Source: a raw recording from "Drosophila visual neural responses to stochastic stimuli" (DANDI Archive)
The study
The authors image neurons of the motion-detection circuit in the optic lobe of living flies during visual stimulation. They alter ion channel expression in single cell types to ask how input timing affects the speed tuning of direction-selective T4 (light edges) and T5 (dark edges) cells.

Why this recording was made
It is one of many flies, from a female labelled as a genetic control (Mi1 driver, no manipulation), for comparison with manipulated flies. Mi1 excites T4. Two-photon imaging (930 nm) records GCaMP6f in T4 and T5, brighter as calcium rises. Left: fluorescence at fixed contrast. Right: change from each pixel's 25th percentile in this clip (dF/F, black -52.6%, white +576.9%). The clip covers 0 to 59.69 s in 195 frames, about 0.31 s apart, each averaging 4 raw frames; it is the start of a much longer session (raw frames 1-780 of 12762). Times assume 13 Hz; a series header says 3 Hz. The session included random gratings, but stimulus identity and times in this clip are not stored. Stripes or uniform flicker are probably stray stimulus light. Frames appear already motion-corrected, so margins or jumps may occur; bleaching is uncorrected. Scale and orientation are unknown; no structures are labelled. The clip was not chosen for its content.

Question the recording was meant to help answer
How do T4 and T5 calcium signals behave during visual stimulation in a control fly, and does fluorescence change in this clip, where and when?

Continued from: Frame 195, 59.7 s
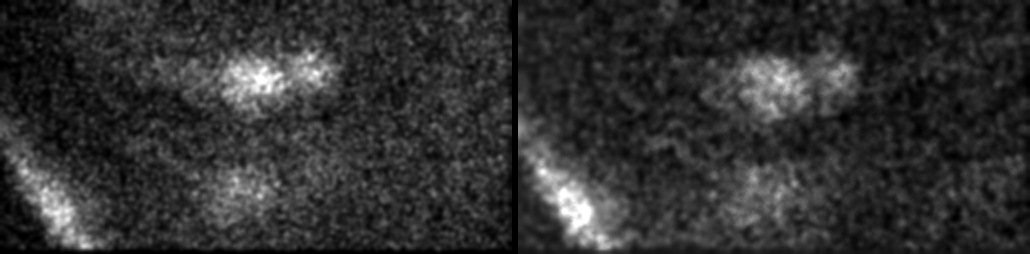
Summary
T4 and T5 dendrites compare inputs from neighbouring points in space, T4 for light edges with Mi1 excitation and T5 for dark edges. Depolarization opens calcium channels, and GCaMP6f reports the calcium with some lag. The labelled neurites, probably lobula plate terminals, start near rest (0.0 s), and small groups fire at 0.9-2.5 s. A strong bout at about 8-13.5 s moves away from the unlabelled zone along the first sheet and deeper second sheet, and along the strip; a cleft-margin row follows at 14.2-15.4 s. Nearly the same sequence returns at 32.6-37 s and from 56.9 s, about 24.6 s apart. Different, mostly weaker responses come at 23.4-28.6 and 46.8-52.3 s, with far-end activity at 41.8-45 s and a brief far-half patch at 53.5 s. A slow, field-wide brightening with the same period, also present in the unlabelled zone, is probably stray stimulus light. The strong sequences start as it rises; the other two bouts come as it falls. Edges crossing a retinotopic map and driving different direction subtypes probably explain the local patches; pumps then clear the calcium.

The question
Mostly answered for where and when. Local calcium rises recur in the first sheet's cleft margin, second-sheet patches and the strip (12.6, 32.9, 59.7 s). Quiet neighbours and opposite changes across the cleft (33.2-33.5 s) argue against stray light, bleaching or focus as their cause. The lulls at 17.2-21.2 and 38.8-41.2 s are locally quiet, but dF/F is raised by about 55-70% nearly everywhere, mainly by the light offset. The repeat at a fixed interval, together with a similar light cycle in three other control flies, makes the main bouts probably visually evoked. Missing stimulus times still prevent separating T4 from T5 or measuring speed or direction tuning. One control fly says nothing about manipulation effects.

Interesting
1. Layers sweep in opposite directions. First-sheet activity shifts away from the unlabelled zone at about 10, 34 and 59 s, while the second sheet's cleft margin shifts toward it at 14-15, 24-28 and 32-33 s. This could be layers of opposite preferred direction, as neighbouring lobula plate layers can have (PMC5582866). Fairly sure of the shifts, less of the cause. Test: present single edges in opposite directions and map receptive fields.

2. Strong sequences accompany rising light, and different responses accompany falling light (23-28, 47-52 s). This could be T4 driven by light edges and T5 by dark ones. Sure of the timing, unsure of the cell types. Test: align to stimulus times and image T4 or T5 alone.

3. The first-sheet core stays slightly raised in bright lulls (17-21, 39-41 s) but not in dim ones (30-31, 53-56 s). It could be a weak sustained response to light, or a slow focus change; high resting signal alone does not explain it. Moderately sure. Test: co-express a calcium-insensitive red protein and compare steady bright and dark screens.

